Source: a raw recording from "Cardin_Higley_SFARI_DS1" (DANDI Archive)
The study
MeCP2 regulates gene expression; its loss causes Rett syndrome and its excess causes MECP2 duplication syndrome. The collection was made to compare large-scale neocortical activity in awake, head-fixed control, MeCP2 knock-down and MeCP2 overexpression mice.

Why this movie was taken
It is one recording of many, not chosen for what it shows: male mouse 113, CRISPR MeCP2 knock-down. Dorsal neocortex, both hemispheres from above, possibly rotated or mirrored. Widefield GCaMP (470 nm excitation) brightens with pooled neural activity; each pixel pools many cells. The authors corrected for blood flow, but changes along the midline and rear veins are likely residual blood signal; mottling is noise. Left: fluorescence, fixed contrast. Right: dF/F against each pixel's mean in this clip, smoothed, black -3.0% to white +6.0%, dim and noisy pixels damped. 200 frames, 0 to 59.7 s, about 0.3 s apart, each averaging 3 raw frames; every 4th image line used, enlarged by interpolation. No motion or bleaching correction was added. Spatial scale not recorded. No stimulus listed. Wheel running (2 s means) at about 26-30, 34-44 (slow at first) and 54-60 s, otherwise 0; face movement is higher at about 24-30, 36-44 and 56-60 s.

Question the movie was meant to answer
Does the cortical signal change over the minute, where, and does any change relate to running or face movement?

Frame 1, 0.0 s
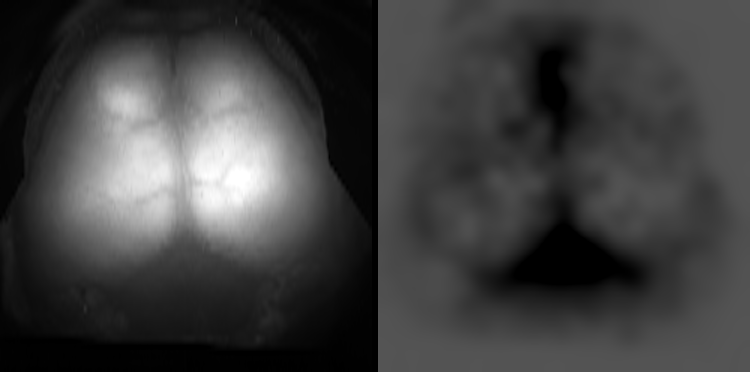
The dorsal neocortex of an awake mouse is at rest here, with pooled activity in both hemispheres about 1% below its average for the minute. Most of the cortical dF/F lies between about -0.6 and -1.3%, with faint, patchy differences too close to the noise to assign to an area, and the wheel is still. Motor areas lie toward the front, somatosensory cortex in the middle and to the sides, and visual and retrosplenial cortex toward the rear. When their neurons fire, calcium enters and GCaMP brightens, so each pixel sums many cell bodies and much neuropil. The uneven raw brightness mostly reflects reporter expression, illumination and overlying vessels, not firing.

The strongest departures are the dark front midline and the dark triangle where the hemispheres part at the rear. These follow the superior sagittal sinus and its junction with the transverse sinuses, so residual blood absorption is the likelier cause than silenced neurons.

In other mice, cholinergic and noradrenergic axons across the dorsal cortex become more active with whisking and walking [PMC10238096], which can shift activity over much of the cortex. Whether running is coupled to cortical activity in this MeCP2 knock-down animal is the question; one recording without a control cannot show what the knock-down changes.

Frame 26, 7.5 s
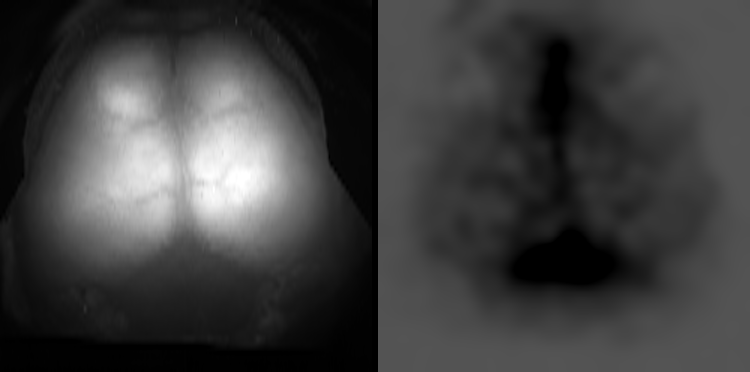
The cortex stays in its quiet, resting state, with no sustained change in pooled activity in any area while the wheel is still. Both hemispheres average about 1% below their mean for the minute, dipping to nearly 2% below at 4.5 s and recovering to about 0.5% below at 6.0 s. Lateral frontal cortex swings most, from about 2% below at 4.2 s to slightly above its mean at 6.0 s, and ends marginally higher than the more medial and posterior cortex, but this is too brief to call frontal activation.

What varies most is the signal over the large veins. The deficit along the superior sagittal sinus and its rear junction shrinks over the first 2.4 s, spreads along the whole midline at 3.6-4.5 s as the cortex and its outer rim also dim, retreats at 6.3 s, and is back at 6.6 s. A recurring loss that follows the sinuses fits changing blood volume better than neurons falling silent together, although a small, brief drop in cortical activity could be hidden within it. The vessels do not shift sideways measurably, so brain movement, unless in depth, is a less likely cause. These swings occur without running, so changes of this size along the midline need no locomotion.

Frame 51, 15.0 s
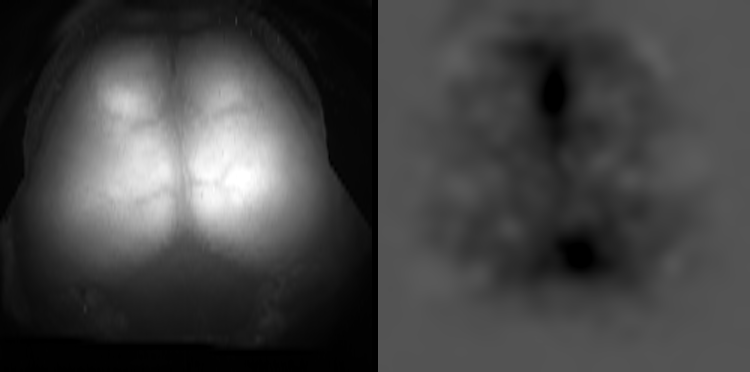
The resting cortex swings up and down as a whole without settling into a new state or recruiting a particular area. Pooled signal drops across both hemispheres at 8.7 and 9.6 s, to 1.7-1.8% below the mean, as the deficit over the sagittal sinus and its rear junction reaches its greatest extent so far. It then recovers to about the mean from 10.8 to 12.3 s, slightly above it in lateral cortex on both sides. It sinks again to about 1% below around 14 s, with the vein deficit much reduced by 15.0 s.

The wheel is still and face movement is only marginally higher around 12-14 s, so running cannot be driving these swings. The cortex and the midline move largely together, and the lateral margin takes part in both directions, so slow changes in blood volume that survived the correction probably contribute. Spontaneous bilateral fluctuations in neural activity are also known in quiet wakefulness, and this signal cannot separate the two. The dips come at irregular intervals, at about 4.5, 8.7-9.6 and 14 s, so they do not establish a rhythm. They do set the resting variability, roughly 1% either side of the resting level, that any running response must exceed.

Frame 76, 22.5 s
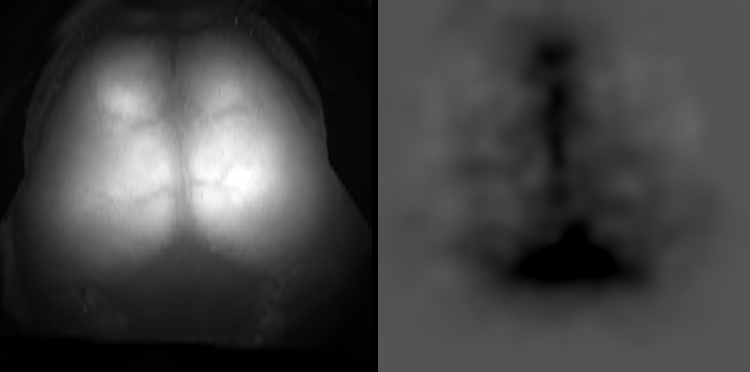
The cortex remains at rest with no area recruited, about 1% below its mean, while the blood-related signal at the rear goes through another large excursion. The deficit at the sinus junction spreads sideways by 16.2 s, along the likely course of the transverse sinuses. Within this interval it is largest at 20.1-21.3 s, when it also reaches forward along the midline, though it covers no more than it did at 4.5 and 9.6 s, and it is shrinking by 22.5 s. More venous blood would absorb more excitation and emitted light, so a slow rise in blood volume is probable. A real dip in the retrosplenial cortex beside the midline remains possible.

Lateral cortex stays about 0.5-1% below its mean and ends marginally higher on one side, within the earlier flicker. Sinus and cortex are coupled only loosely here, and the front midline eases at 18.6 s while the rear persists. The wheel is still and face movement has not yet clearly risen, so this excursion needs no running to explain it.

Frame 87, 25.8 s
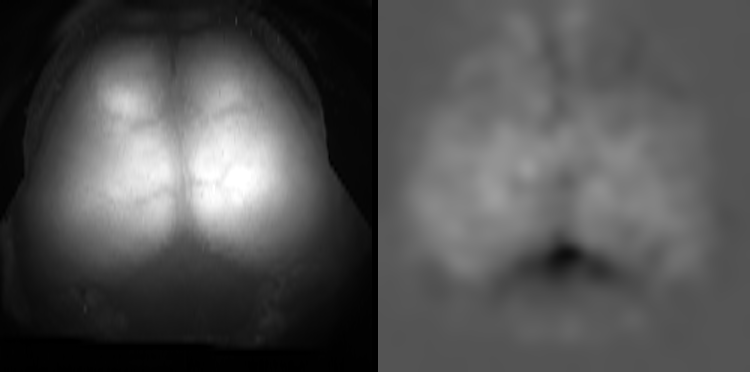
Much of the dorsal cortex switches together from its quiet state to raised pooled activity, the first change that clearly exceeds the resting swings. A small swing at 23.1-23.4 s brings both hemispheres almost to their mean and eases the sinus deficit, then both sink back. The cortex is still about 0.7% below its mean at 25.5 s, and by 25.8 s it is roughly 1-2% above it in middle and posterior cortex, probably including somatosensory and visual areas. Frontal cortex rises less.

Face movement averages higher from 24 s and running from 26 s, so the cortex stays quiet through most of the first interval and brightens close to the start of running. The 2 s averages cannot show which leads. In other mice, cholinergic and noradrenergic axons in the cortex become active with face movement and shortly before walking begins [PMC10238096], and such arousal input is probably at work here.

A rise within 0.3 s suits calcium better than slow blood-volume change. However, the sinus deficit shrinks at the same moment and tissue behind the cortex brightens faintly, so residual blood signal and scattered light may contribute. The vessels do not shift sideways, which makes brain movement a weaker explanation.

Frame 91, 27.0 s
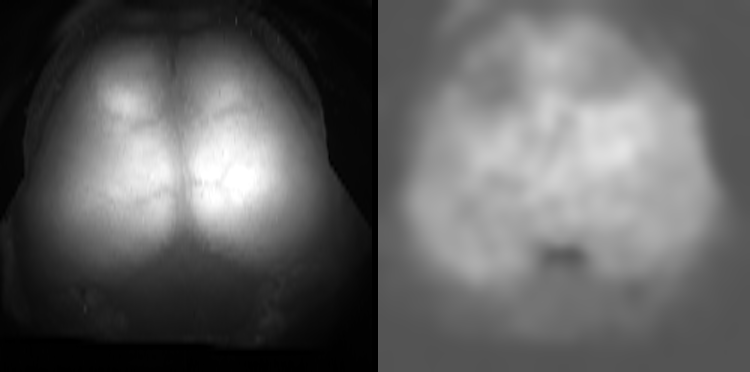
The cortex moves into a stronger, more widespread active state as running begins. The rise seen at 25.8 s does persist in middle and posterior cortex, but not smoothly: at 26.1 s frontal cortex and the midline dim while the rear sinus deficit deepens, a pattern that suggests residual blood signal. Activity then climbs steeply from 26.4 to 27.0 s, reaching roughly 3-5% above the mean across much of both hemispheres. Medial frontal cortex joins late, while a more lateral frontal patch on each side lags.

One hemisphere leads with a patch in middle cortex that stands out by 26.4 s and stays strongest through 27.0 s. It probably includes limb somatosensory or adjacent motor cortex, where stepping would add sensory feedback and motor drive to a global arousal input. The patch favors real neural recruitment, but the sinus deficit shrinks as the cortex brightens, so blood probably inflates the total. The faint gain behind the cortex may be light scattered from active tissue, since widefield fluorescence gathers from about a millimetre around each point [PMC7647397]. The vessels do not shift sideways during the climb.

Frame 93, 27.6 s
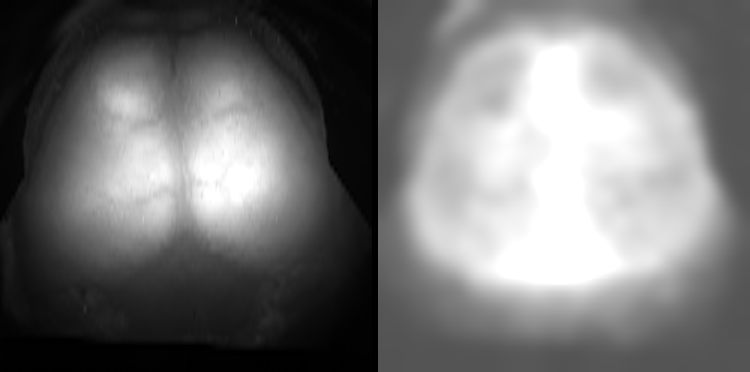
The active state deepens across both hemispheres as the mouse runs, but the largest new signal lies over the midline and is probably not mainly neural. Lateral and posterior cortex climbs to roughly 4-5% above its mean and middle cortex to nearly 6%. The middle-cortex patch that led in one hemisphere gains a clear counterpart in the other by 27.6 s, which fits bilateral recruitment of limb somatosensory or adjacent motor cortex during stepping. The lateral frontal patches rise too but still lag, so the activation is broad without being uniform.

The sagittal sinus brightens in separate front and middle segments at 27.3 s, while its rear junction goes from deficit to excess. By 27.6 s the whole midline and rear triangle exceed the +6% display limit, hiding their peak. In other running mice, blood content falls early in the large veins draining to the sagittal sinus and in meningeal veins [PMC11931294], and most dural vessels constrict [PMC4181491]. Less blood would absorb less light, so venous emptying probably explains this reversal, with imperfect blood correction letting it through. The vessels do not shift sideways enough to produce it. Medial motor and retrosplenial cortex may also be active, but cannot be separated from it here.

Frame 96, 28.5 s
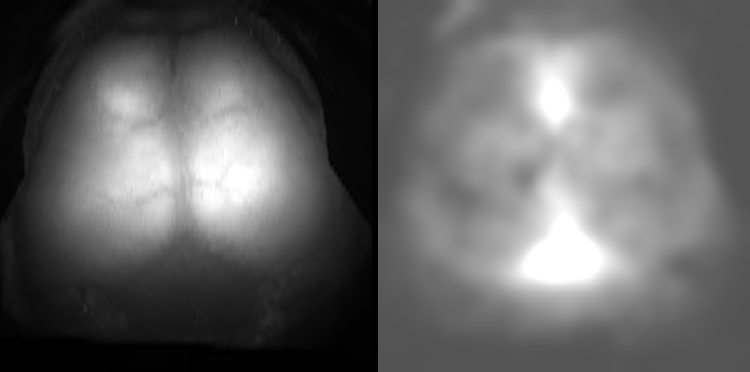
The broad activation peaks and begins to subside while the mouse is still running and moving its face. Both hemispheres fall from roughly 4-5% above their mean to about 2% by 28.5 s, slowly at first and then faster after 27.9 s. This suggests that the cortex responds most strongly to running onset, perhaps through a brief burst of arousal input followed by adaptation. Calcium clearance and indicator decay could produce a fall this fast once firing drops. Vessel dilation commonly follows such activation, so added blood absorption may exaggerate the decline.

The middle-cortex patches remain slightly above neighboring cortex on both sides, consistent with continuing limb sensory and motor activity, while lateral frontal cortex stays lower.

The midline excess narrows and separates by 28.2 s, leaving front and rear segments still beyond the display limit. Their persistence as the cortex dims supports a separate, vein-related or movement-related component, although medial neural activity cannot be excluded.

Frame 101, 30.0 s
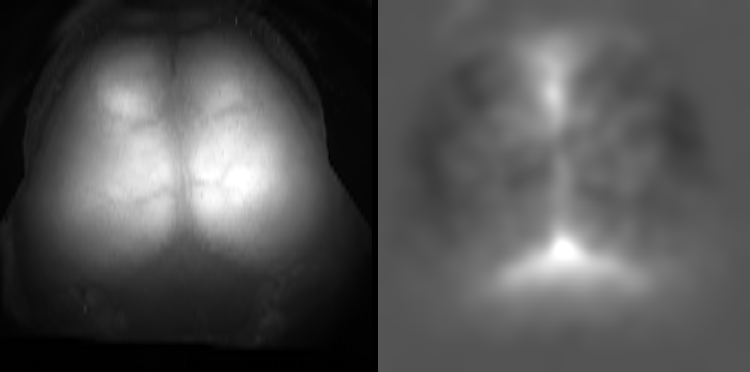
The cortex gives up most of its running-related activation as the bout and the raised face movement end near 30 s. Lateral frontal cortex and the outer rim drop first, reaching or falling below their mean by 29.1-29.4 s. The paired middle-cortex patches stay raised through 29.7 s, then fade almost to baseline by 30.0 s. Their longer survival supports sustained limb somatosensory or motor activity during stepping, on top of a global arousal response that was already waning.

The decline is uneven, with a slight rebound at 29.7 s shared by cortex and midline, so some of these steps may be residual blood signal. The sub-baseline lateral margin could likewise reflect delayed vessel dilation rather than suppressed firing.

Much of the sinus junction stays beyond the display limit until 29.7 s. By 30.0 s only a small core does, and the remaining excess extends sideways, probably along the transverse sinuses. This vein-shaped signal outlasting the cortical response strengthens the case for a mainly non-neural source.

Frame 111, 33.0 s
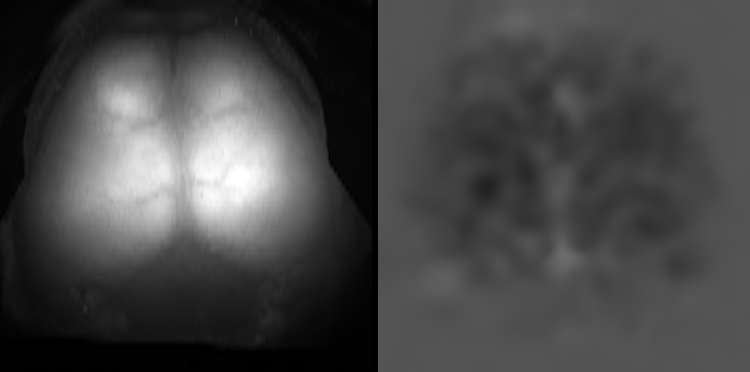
The cortex returns to its quiet state after running stops, with a brief undershoot confined to its lateral part. By 30.6 s both hemispheres average about 1% below their mean for the minute. That is no lower than before running, because the mean includes the active bout. The lateral rim, however, falls to 1-2% below its mean, against about 0.5% before the run, while posterior medial cortex stays near zero, above its earlier resting level. The rim recovers over the next second and the tissue settles 0.5-1% below its mean. The paired middle-cortex patches do not reappear, as expected if they depended on stepping.

Withdrawal of arousal input may briefly lower lateral firing, but vessels on the cortical surface dilate during running in other mice [PMC4181491], and dilation outlasting the bout would also darken the cortex.

A core of the sinus junction stays beyond the display limit through 30.9 s, then fades over about 2 s, its lateral extensions first, leaving only a trace by 33.0 s. The front midline fades too. This slower recovery fits venous blood volume readjusting better than calcium clearing from neurons.

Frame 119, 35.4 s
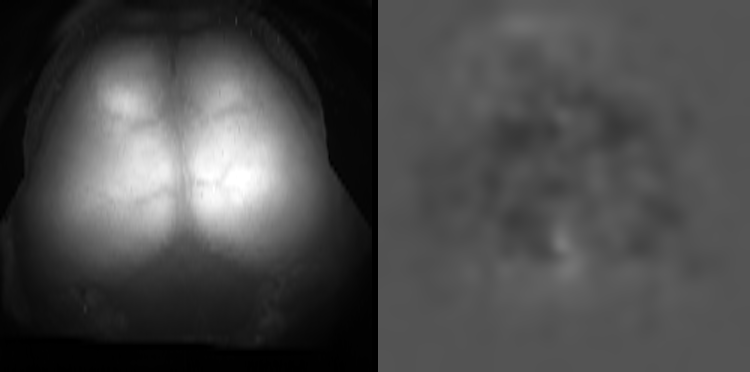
The cortex stays in its quiet state through 35.4 s, in the interval when the wheel first turns again. Both hemispheres drift from about 0.9% below their mean at 33.0 s to roughly 0.2% below, with patchy differences that do not persist, and the paired middle-cortex patches do not return. The wheel averages only 2 cm/s over 34-36 s, which could be slow turning throughout or a brisk start in the last fraction of a second. The cortex therefore cannot be said to ignore running here. Face movement averages no higher than in the preceding seconds. The slight drift may be a last recovery from the first bout or a gentle rise in arousal, and it lies within the earlier resting swings.

The sinus junction changes alone, from a deficit at 33.3 s to an excess of about 2% at 34.2-34.8 s that narrows and fades by 35.4 s. Its independence from the cortex again argues for a mainly non-neural source. The reversal within 0.9 s is faster than the slow fade at 31-33 s, so more than one vascular process may be involved. The vessels do not shift sideways at this time, so a change of posture is not needed to explain it.

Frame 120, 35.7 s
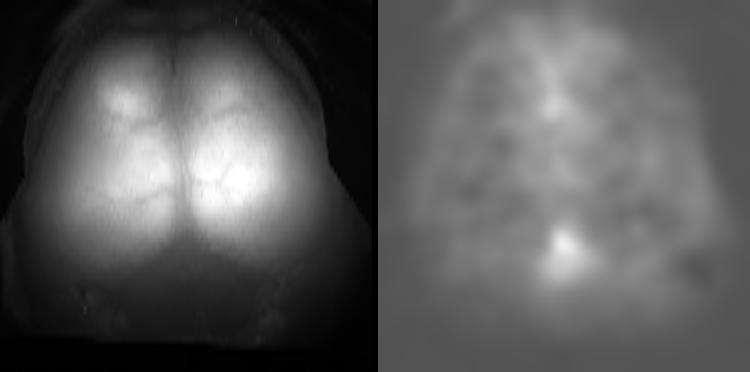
The whole dorsal cortex leaves its quiet level within 0.3 s, just before running and face movement both average much higher from 36 s. Both hemispheres go from slightly below their mean to about 1-2% above it, with medial frontal cortex somewhat higher. The low wheel average for 34-36 s would fit a run beginning at about this moment, so running onset and rising arousal cannot be told apart here.

Part of this first step may not be neural. The largest gains lie over the sinus junction and the front midline, each up by about 3.5%, about twice the gain of the cortex, while the outer rim and the tissue behind the cortex brighten too. In other mice the large midline veins lose blood at running onset [PMC11931294], which would brighten them in this way, and the vessels do not shift sideways. Even so, middle cortex rises by about 2%, as much as in the first step at 25.8 s, and posterior cortex by about 1.5%, so a neural response is probably beginning. The paired middle-cortex patches are not yet distinct. A sustained rise within the hemispheres would strengthen the neural reading.

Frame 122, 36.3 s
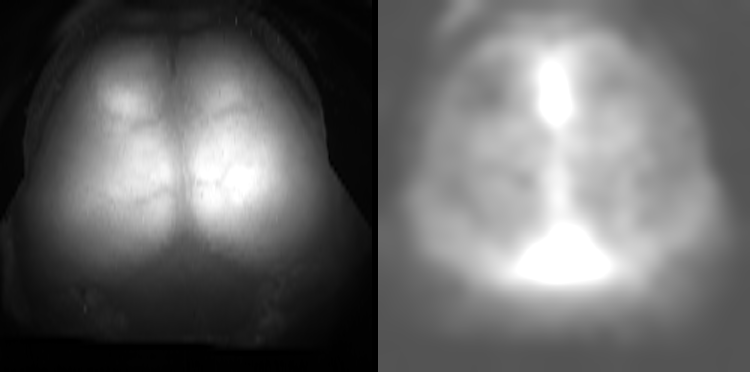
The cortex sustains and builds its activation as face movement rises and the mouse runs fast, though vein-related signal again dominates. Both hemispheres climb from about 1-2% above their mean to roughly 3% by 36.3 s, nearer 4% in middle cortex. A lateral frontal patch on each side lags, as at the first bout. That repeated regional pattern supports a real arousal- or running-linked response. The paired middle-cortex patches are only beginning to separate from their surroundings, so a limb-related component cannot yet be claimed.

The sinuses gain faster than the cortex from the first frame here. At the first bout they seemed to surge late, but they started from beyond the lower display limit, which hid part of their climb, so the two onsets may differ less than they look. The rear junction reaches the display limit by 36.0 s and spreads into a broad triangle by 36.3 s, joined by the front midline and a weaker strip between them. The posterior-lateral rim and tissue behind the cortex also brighten, partly perhaps by scattered light. A fall in venous blood probably inflates this onset, leaving the neural share uncertain; sideways brain movement is not detectable.

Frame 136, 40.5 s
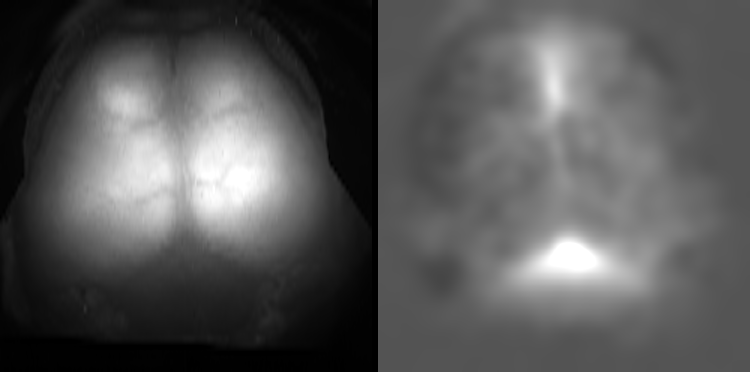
The cortex holds its activation for about two seconds and then loses most of it as the mouse slows, although face movement stays high. Both hemispheres stay roughly 2.5-3% above their mean through 38.4 s. By 39.0 s the outer rim and lateral frontal cortex have dropped, and after a brief rebound near 40 s most tissue is within about 1.5% of its mean by 40.5 s. Wheel speed averages 36 cm/s at 36-38 s, 24 at 38-40 s and 12 at 40-42 s while face movement barely changes, so the decline could follow running speed as well as fading arousal input. Vessel dilation could deepen it.

Paired middle-cortex patches now stand out, from about 37.2 s and clearly at 37.5-38.4 s. They outlast the rim, remaining through 40.2 s before weakening. They suggest limb somatosensory or motor recruitment, and their weakening as the wheel slows is compatible with a link to stepping.

The sinus junction is broadest at 37.8-38.4 s, then contracts; only its core exceeds the display limit by 40.5 s. Its survival beyond the cortical response again favors a mainly vascular source.

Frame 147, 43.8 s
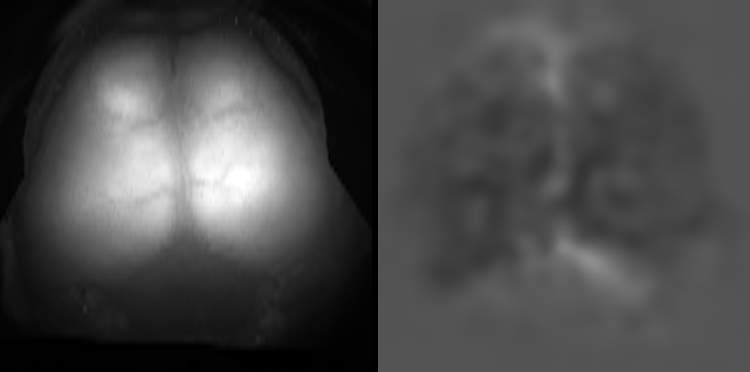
The cortex hovers just above its mean while the mouse runs more slowly, then drops below it as the bout and the face movement end near 44 s. Both hemispheres sink to about their mean at 41.1 s, with the lateral rim and one lateral frontal region 0.6-0.9% below. They recover to roughly 1% above by 42.0 s and hold near 0.7% until 43.2 s. Wheel speed averages only 12 and then 7 cm/s, so the failure to regain the onset level may reflect slower running as much as fading arousal drive. The 42.0 s rise includes a broader sinus-junction excess, so blood probably contributes. Middle cortex stays about 1% above neighboring cortex from 41.7 to 43.5 s, more so in one hemisphere, which fits limb-related activity continuing with the wheel.

By 43.8 s most tissue is about 0.6% below its mean and that middle-cortex difference has gone, as expected if it depended on stepping. Waning arousal may also lower firing. The midline excess collapses in the same 0.6 s, leaving a streak probably along one transverse sinus. The vessels do not shift sideways to match, so rapid venous refilling is possible, but so fast and lopsided a loss is not explained.

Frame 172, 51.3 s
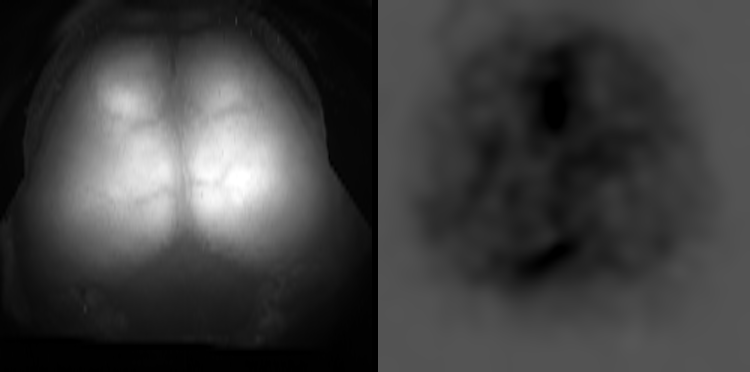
The cortex returns to rest after the second bout and resumes the bilateral swings seen before running, at the same average level of about 0.9% below its mean. At 45.0 s a middle region in each hemisphere is 1.3-1.6% below its mean, close to its level before any running, so this bout leaves no clear undershoot. Posterior medial cortex is near its mean by about 46 s. Both hemispheres dim at 47.4-48.0 s, partly recover laterally at 48.9 s, then fall to about 1.5% below at 50.1 s, no deeper than the resting dips at 4.5 and 8.7 s. They stay almost as low at 51.3 s.

The wheel is still and face movement low, so low arousal may reduce firing. However, the front midline and sinus junction reach the -3% display limit at 50.1 s, which favors added venous blood. The unchanged resting level argues against appreciable bleaching.

The junction keeps a small excess at 45.0 s, wavers around zero until about 47 s, and is in deficit from 47.4 s, slower than the abrupt partial loss at the end of running. Slow venous readjustment remains plausible for this later part.

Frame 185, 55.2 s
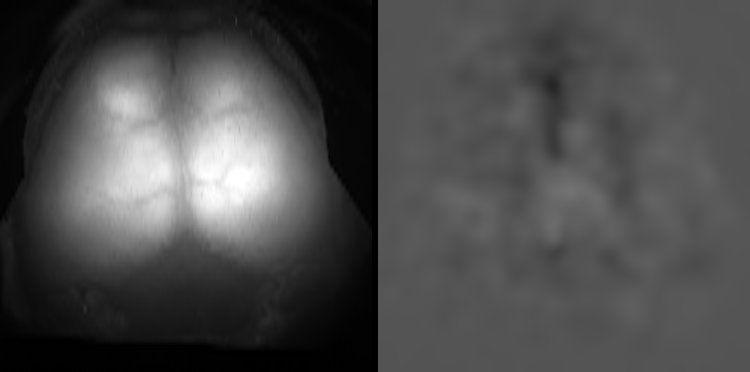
The cortex climbs out of a resting dip and regains its mean for the minute before the third bout's broad active state. Both hemispheres rise briefly at 51.9 s, dim again to about 1.4% below at 53.1 s, then climb by roughly 1.5% over about 2 s, to near their mean at 54.6 s and marginally above it at 54.9 s. This may be a gentle rise in arousal before running, although it is little larger than earlier resting swings. The wheel averages 5 cm/s over 54-56 s while face movement averages slightly higher than before. That average could come from a start late in the interval, so the cortex cannot be said to ignore running here.

The sinuses follow a different course. Their deficit stays deep as the cortex begins to recover, joins along the whole midline at 53.4 s, and is almost gone at the rear by 55.2 s. It deepens while the wheel is still, so venous blood filling at rest is probable. Its fast retreat at 54.6-55.2 s, with no sideways shift of the vessels, could reflect the veins beginning to empty around the start of running.

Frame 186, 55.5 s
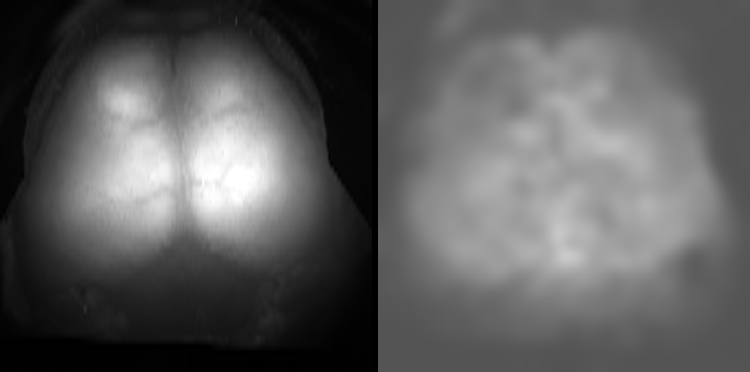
The whole dorsal cortex switches into a raised state within 0.3 s, in the interval when the wheel starts turning and just before running and face movement average much higher from 56 s. Both hemispheres go from about their mean to roughly 2-3% above it across middle and posterior cortex, while a lateral frontal patch on each side lags, as at both earlier onsets. The wheel average for 54-56 s, 5 cm/s against 33 afterward, would fit a run that begins near this moment. This step, like the one at 35.7 s, may therefore mark running onset itself, and it cannot show whether arousal leads.

The cortex gains about 2.2% here and the sinus junction about 3.8%, compared with 1.7% and 3.5% at 35.7 s, so the neural share is at most modestly larger. One hemisphere adds a brighter band from medial frontal into middle cortex, possibly motor or limb somatosensory recruitment, but without a clear matching partner. The front midline deficit vanishes and the rim and tissue behind the cortex brighten simultaneously. Venous emptying and scattered light probably contribute, while the vessels do not shift sideways.

